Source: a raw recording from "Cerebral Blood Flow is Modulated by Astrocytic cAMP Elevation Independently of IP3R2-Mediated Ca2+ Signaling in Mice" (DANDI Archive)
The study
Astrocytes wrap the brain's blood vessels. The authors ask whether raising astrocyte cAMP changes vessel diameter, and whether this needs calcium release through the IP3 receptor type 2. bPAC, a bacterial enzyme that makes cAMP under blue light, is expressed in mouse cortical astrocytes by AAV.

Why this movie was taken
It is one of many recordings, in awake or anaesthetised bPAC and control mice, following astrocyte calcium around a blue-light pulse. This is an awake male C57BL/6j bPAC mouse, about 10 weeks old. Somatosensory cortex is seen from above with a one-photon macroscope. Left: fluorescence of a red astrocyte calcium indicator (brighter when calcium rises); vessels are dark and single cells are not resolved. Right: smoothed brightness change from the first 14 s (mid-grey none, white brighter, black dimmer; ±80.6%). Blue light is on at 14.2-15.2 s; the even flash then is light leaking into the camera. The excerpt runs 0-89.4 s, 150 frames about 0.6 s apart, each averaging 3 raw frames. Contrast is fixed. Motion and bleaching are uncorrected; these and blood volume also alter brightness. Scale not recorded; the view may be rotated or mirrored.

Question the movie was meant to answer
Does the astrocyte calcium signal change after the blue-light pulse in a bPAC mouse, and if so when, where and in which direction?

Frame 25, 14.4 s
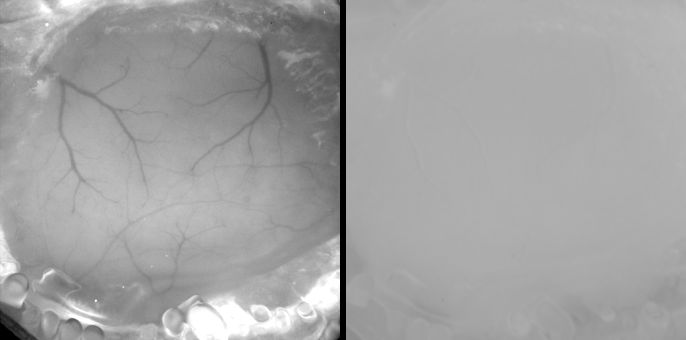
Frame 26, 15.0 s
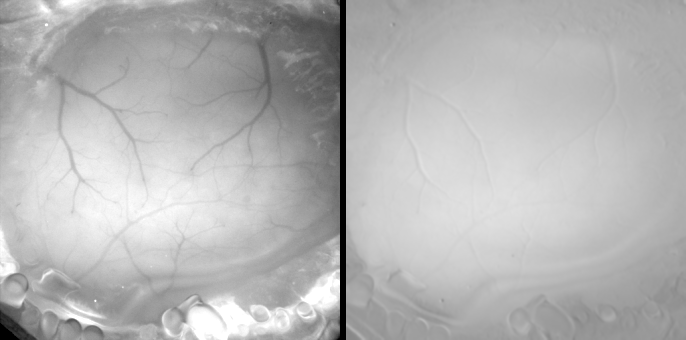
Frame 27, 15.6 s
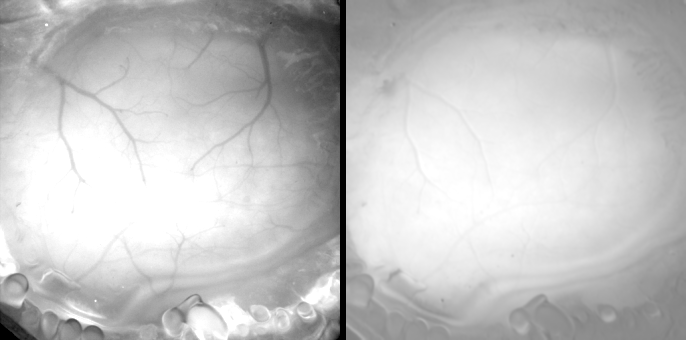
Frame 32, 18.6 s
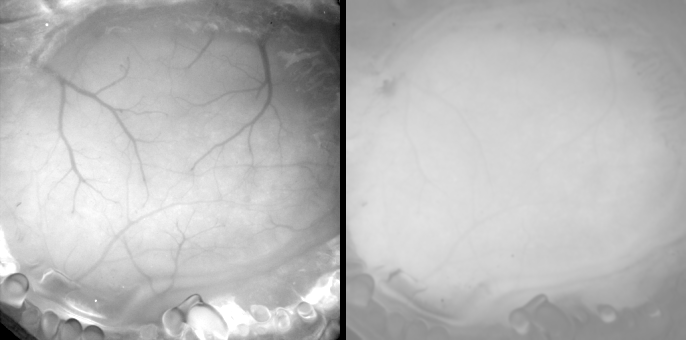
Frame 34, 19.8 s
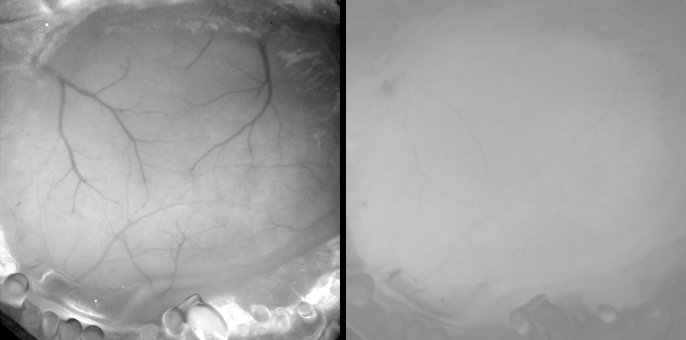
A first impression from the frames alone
Astrocyte calcium rises across the window within about 1 s of blue light, keeps rising after light-off, then collapses within about 7 s. Seen: the cortex exceeds the even flash by 15.0 s. At 15.6 s, with the light off, it stands 40-77% above baseline. It peaks near 16.2 s, clipped centrally, and has mostly fallen by 22.8 s, with no travelling front at 0.6 s sampling. Established: bPAC starts quickly and decays over about 10 s in the dark, and cAMP alone does not open IP3 receptors. Inference: calcium falls while cAMP is probably still raised, so the cells may respond to the rise of cAMP and then adapt, instead of reporting its level. Startle may enlarge the awake response. According to the earlier comparison, the same mouse under anaesthesia gives a smaller, later peak without movement.

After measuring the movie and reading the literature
Blue light briefly brightens astrocyte calcium across cortex
In five of five recordings from three mice whose astrocytes make cAMP under blue light, a short flash was followed by a brighter astrocyte calcium signal across the window that mostly faded within about ten seconds, roughly as ordinary astrocyte calcium surges do; what causes the rise was not tested here.

What is missing comes first: no quiet awake control, anaesthetised control, cAMP trace, knockout or blocker could be examined, so the cause is inferred.

Astrocytes in this mouse carry a bacterial enzyme that makes cAMP in blue light, and a red calcium indicator. The brightening that the first reader saw is there. At 15.0 s central cortex stands at 54% against 15% for cement. At 15.6 s the light is off and cement drops to 10%, yet cortex climbs, also in unclipped regions (59 to 69%, 48 to 58%), to a peak at 16.2 s. It halves in 3.6 s. About 11% is left at 22.8 s, and the trace returns below baseline only after 74 s, so 'collapse' is a little strong. Frame averaging blurs the onset and clipping hides the central peak, but neither could make brightness rise in the dark.

It repeats in 5 of 5 bPAC recordings from 3 mice; continued growth after light-off is clear in 4 of these 5. The most useful is the same mouse anaesthetised: from a still baseline, a 200 ms pulse is followed by a climb to 42% over about 3 s. Leak, movement and fast indicator photoactivation do not fit that, and startle is unlikely. Measured without much clipping, the main movie's response map resembles the anaesthetised one (0.88-0.89) more than its own unprompted surges (0.50-0.81).

Against this: the one awake control showed no added peak, but was already in a surge, and it then fell slightly more slowly than in an unprompted event, leaving room for up to about 4% of direct light effect. In 3 of 4 awake bPAC movies the trace crept up by a few percent before the light. Size does not show that wakefulness enlarges the response: the same mouse gave at least 72%, 24%, and 42% under anaesthesia.

I put a bPAC-dependent part at about 82%. The further idea, that cells answer the rise of cAMP and then adapt, is untested. With one rule for all events, the evoked half-fall is slower than unprompted surges in the main movie, at their upper limit in a second mouse and ordinary in a third. An ordinary surge and slow indicator would do. Calcium may still end before cAMP, since a neuronal bPAC readout halves in 10 s, but under anaesthesia calcium fell more slowly.

The paper could not be opened; its title and record imply that it reports this calcium rise. In culture a light-driven Gs receptor already raised astrocyte calcium through adenylate cyclase and phospholipase C. This is a sound, expected result, and its timing would need an aligned cAMP trace.

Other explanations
1) Light leak: excluded after 15.6 s, as cement falls while cortex climbs; <2%. 2) Blue-light photoactivation of the red indicator as main cause: about 5%. The indicator is not named in the record; R-GECO1 shows it with half-lives 0.56-0.94 s, RCaMP does not. A climb over about 3 s after a 200 ms pulse does not fit. Against excluding it wholly: after the light the control fell somewhat more slowly (11.1, 8.3, 4.9, 2.7%) than in its unprompted event at 54 s (11.0, 5.5, 1.5, -1.2%), so a light-linked addition of up to about 4% is possible. 3) Startle or noradrenaline: about 12% as main cause in this movie, about 50% as contributor. Startle raises cortical astrocyte calcium and awake control mice dilate to cortical LED light, attributed to seeing it. It does not readily explain the anaesthetised movie. The reader's idea that startle enlarges the awake response is not supported by size: the same mouse gave at least 72% in one awake movie, 24% in another and 42% under anaesthesia with a shorter pulse. 4) Blood-volume change: expected to darken, not brighten by 70% (inference). 5) Cells report the rise of cAMP and then adapt: about 12%. Neuronal bPAC readout peaks at 1.2 s and halves 10 s later, so calcium may end first, but no cAMP was measured, and under anaesthesia the fall is slower (half 4.8 s and quarter 8.4 s).

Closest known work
Nearest, opened: PMC4169180: in cultured astrocytes a light-driven Gs receptor (optoβ2AR) raised calcium; blocked by adenylate cyclase and phospholipase C inhibitors, and strongly reduced by apyrase or a P2Y1 blocker. Same: a light-driven cAMP pathway raises astrocyte calcium. Differs: culture, a receptor and not bPAC. Left as new, if the source paper does not already report it: bPAC, living cortex, the time course. Others opened: PMC6981284, noradrenaline-evoked calcium peaks earlier and is shorter than cAMP, but calcium there is alpha-1 driven. PMC10487464, Optoα1AR in astrocytes, LED response in awake control vessels; Gq. PMC8019746, astrocytic Optoα1AR; Gq. PMC12554215, red-light cyclase in cortical astrocytes; the passages read give no calcium response to it. PMC8522238, bPAC timing in neurons. PMC3586699, red-indicator photoactivation. Abstract only: PMC13355343, calcium-cAMP crosstalk in olfactory bulb astrocytes.

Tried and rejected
Leak, clipping, image shift and repeated frames as the source of the rise. Travelling front in the anaesthetised movie. A long plateau as a second effect: 45-60 s means +8.8, +4.3, +5.1% in three mice but -0.1% in the main mouse's other awake movie and -4.0% under anaesthesia, so inconsistent. The first decay comparison used hand-set baselines; a check replaced it with one rule and showed my earlier 'no faster than any surge' was too broad (bPAC54 evoked 1.8 s lies inside its range 1.4-4.3 s; six surges, four slower). The first map comparison used clipped frames; a check used nearly unclipped ones and reversed its lean towards arousal. In the second awake movie the detected peak is the leak itself, so its call-31 decay is not used; measured from 16.2 s its half-fall is 1.8 s, slightly above its two small surges (1.6 and 1.0 s). A check ended in a plotting error after its numbers were printed. Awake versus anaesthetised size is confounded by pulse length (1 s versus 200 ms).

